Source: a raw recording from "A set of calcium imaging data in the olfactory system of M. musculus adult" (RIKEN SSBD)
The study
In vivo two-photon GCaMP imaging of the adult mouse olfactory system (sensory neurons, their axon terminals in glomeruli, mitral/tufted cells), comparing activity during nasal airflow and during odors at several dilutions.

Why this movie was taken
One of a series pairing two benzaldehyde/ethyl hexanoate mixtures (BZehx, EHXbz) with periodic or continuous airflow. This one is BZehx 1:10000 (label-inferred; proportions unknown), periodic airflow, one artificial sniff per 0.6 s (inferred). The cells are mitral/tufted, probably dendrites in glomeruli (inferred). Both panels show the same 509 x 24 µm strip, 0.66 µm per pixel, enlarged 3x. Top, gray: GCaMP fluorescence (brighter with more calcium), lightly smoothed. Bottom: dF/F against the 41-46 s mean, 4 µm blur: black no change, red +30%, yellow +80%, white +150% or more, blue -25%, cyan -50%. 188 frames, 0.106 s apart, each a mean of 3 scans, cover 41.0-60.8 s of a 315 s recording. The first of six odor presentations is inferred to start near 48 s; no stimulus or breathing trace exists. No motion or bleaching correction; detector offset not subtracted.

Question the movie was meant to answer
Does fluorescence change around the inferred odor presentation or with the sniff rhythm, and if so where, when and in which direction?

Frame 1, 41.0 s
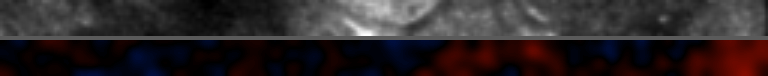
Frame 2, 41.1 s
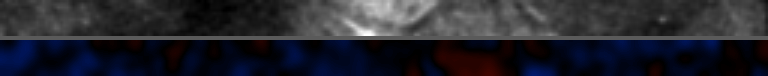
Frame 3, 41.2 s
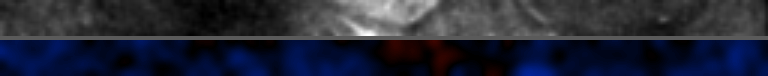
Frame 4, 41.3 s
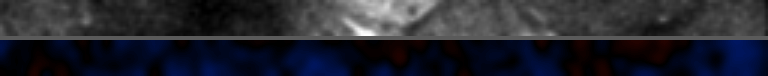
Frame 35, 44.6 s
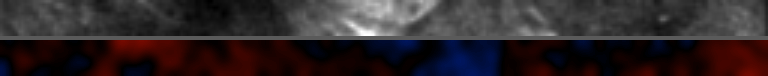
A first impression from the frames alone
Isolated bursts skip most airflow cycles but seem to fall at one phase, when the neighbours are low. Seen in frames: this neuropil brightens alone, as a unit, near 45.4, 47.1-47.2 and 47.8 s, and again at 57.9 and 58.5 s. The notes add events at 41.0 and 44.1 s. Both strong pairs are about one 0.6 s cycle apart. Folded by hand on a 0.6 s period, all events, including the odor-time peak near 49.5 s, fall within about one third of the cycle. This is close to the phase when the end glomeruli are low, and the 49.5 s peak falls near the dip between the two odor waves. Earlier notes called these bursts irregular. Inference: the glomerulus may be an excitable unit, perhaps through external tufted cells, that each pulse (or the release of inhibition after it) can trigger but usually does not. Its 'late' odor latency could then be its preferred airflow phase rather than slow receptor binding. The displayed frames are a selection and the period is rounded, so phase clustering is not proven.

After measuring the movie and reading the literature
Airflow pulses time one glomerulus's bursts
In short excerpts from what is probably one mouse, one small ball of nerve endings in the olfactory bulb flashed in both steady and pulsed air, but only in pulsed air did the flashes line up with one part of the pulse cycle (21 of 23), when most neighbours are dim.

One glomerulus, between the bright central glomerulus and the thin curved processes, flashes as a whole while most neighbours do not. Pixels that follow its trace form a patch bounded by that glomerulus in all four movies. The listed bursts are present at +12% to +30%; the first-frame event cannot be judged.

What could not be tested comes first: there is no pulse trace, no other pulse period, no full recording and no cell identity. Cause and mechanism are therefore open, and phase is measured against neighbours, not inhalation.

The phase claim holds. With pulsed air, 21 of 23 bursts fall within 40% of the cycle; with continuous air, 7 of 19 do, as chance predicts. A window set by either periodic movie captures 12 of 13 or 9 of 10 bursts of the other. The end glomeruli peak near phase 0.3 and this one near 0.7. Only 10 and 13 of 26 cycles carry a burst, but burst size is graded near the noise, so true failures are not shown.

Bursts continue under continuous air, so sniff pulses are not required. Whether pulses leave their rate unchanged is unresolved: 23 against 19, ratio 1.21, interval 0.63-2.35. I infer that pulses time ongoing activity; inhibition and external tufted cells are guesses.

The main rival is addition: random bursts detected on the crests of a small ripple. Pooled, a ripple of the measured size reaches R 0.79 in 1-2% of resampled runs; in a single movie the chance is 8-13%, so it remains alive. Against my reading too, an interval shuffle was not significant, recurrence in the autocorrelation appears in only one periodic movie, and two neighbour subtractions removed the lock in the EHX movie, though a four-region regression kept it.

Could processing produce this? Averaging three scans gives 5.7 frames per cycle, enough to place phase but coarse. Smoothing and gamma apply equally to the continuous movies, which show no lock. Lateral motion carries no rhythm; focus shift is not testable. Excerpting matters most: about 16 s per movie outside odor, one field, probably one animal.

Odor latency does not look like a preferred airflow phase: the lag behind the left glomerulus is 0.29-0.30 s in periodic and 0.22-0.32 s in continuous air, from one presentation per movie.

The source paper was not found; the record has no text. The nearest opened paper, PMC3027679, already shows pulsed but not continuous nasal air timing rat bulb output. What remains is a single-glomerulus case: sparse bursts present under both airflows and phase-confined under one.

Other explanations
1. ADDITIVE SUM (about 25%): random bursts on a small every-cycle ripple, detected on its crests. Pooled test with a ripple of measured size: P(R>=0.79)=0.019, or 0.009 when fitted amplitude matches; at whole-frame R 0.77 this would be somewhat larger, and in single movies it is 0.08-0.13. A ripple twice the measured size reaches mean R 0.74. After subtracting the fitted ripple, R=0.61, n=16, p=0.0016. Disfavoured when pooled, not excluded.
2. BLEED FROM THE CENTRAL GLOMERULUS (under 10%), phase 0.80-0.83. Against: burst map is confined to another glomerulus; regressing out central, right, dark and left regions leaves R 0.64 (n=8, p=0.033) and 0.66 (n=10, p=0.009); fitted bleed is about zero in continuous movies (-0.07, 0.05). For: forcing a 30% subtraction abolishes the EHX lock (R 0.24; main stays 0.67); a regression including a septum strip also abolished it (R 0.28, p=0.28; main stays 0.71), though that strip overlaps the burst area.
3. PULSE-TRIGGERED EXCITABLE UNIT (first reader; about 10% as the whole story): 19 bursts without sniff pulses show pulses are not necessary. Some bursts may still be pulse-triggered; the rate interval allows it.
4. ODOR LATENCY AS PREFERRED AIRFLOW PHASE: lag from left to late glomerulus is 0.29, 0.30 s (periodic) and 0.32, 0.22 s (continuous). A similar lag without sniff rhythm argues against it, but odor looks pulsed in all four and only one presentation each was seen.
5. Lateral motion: no sniff rhythm (R2 <=0.01), correlation with trace <=0.23. Focus change along z: not testable.

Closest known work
PMC3027679 (opened), nearest: in tracheotomised rats, pulsed deodorised nasal air makes most air-sensitive mitral/tufted units respiration-synchronised; continuous air evokes no slow field rhythm, and it cites continuous mitral firing under continuous air. Same: pulsed, not continuous, airflow times output activity. Left as new: sparse bursts of one glomerulus as a unit, seen under both airflows and phase-confined in one.
PMC3166066 (opened): spontaneous bulb firing survives olfactory nerve block, 67% of units respiration-synchronised. Same: spontaneous activity not mainly driven by the nose. Differs: rat units; synchrony also survived the block.
PMC7378796 (opened): mitral and tufted cells prefer different sniff phases without odor, in GCaMP and electrophysiology. Differs: cycle averages.
PMC6597857 (opened): artificial inhalation; clean air excites 9.5% of superficial tufted cells and can suppress ongoing activity. Differs: single cells, 0.25 Hz.
PMC3610170 (opened): sniff-linked mitral/tufted fluorescence in clean air across the whole bulb. Differs: shared signal.
PMC4254087 (opened): mitral bursts with respiratory entrainment, but lasting >100 s.
PMC5776129 (not opened, abstract): spontaneous external tufted and mitral discharge in slices.

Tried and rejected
Rejected as causes: lateral motion, duplicate frames, saturation (about 0.05% of gray pixels). First registration run crashed, rerun in a check. Interval-shuffle null: low power, not significant. Septum regression: strip overlaps the burst region. Autocorrelation: inconsistent between periodic movies. My earlier statement that rate is unchanged: narrowed after the rate interval 0.63-2.35. Earlier statement that neighbouring regions show no events: true for left and both central regions, but thin processes gave 5 and 7 and the upper right 0 and 3 under continuous air, so bursting is not unique to this glomerulus. Continuous neighbour-regressed EHX gave R 0.53, p=0.10 at another phase (0.14), not significant.

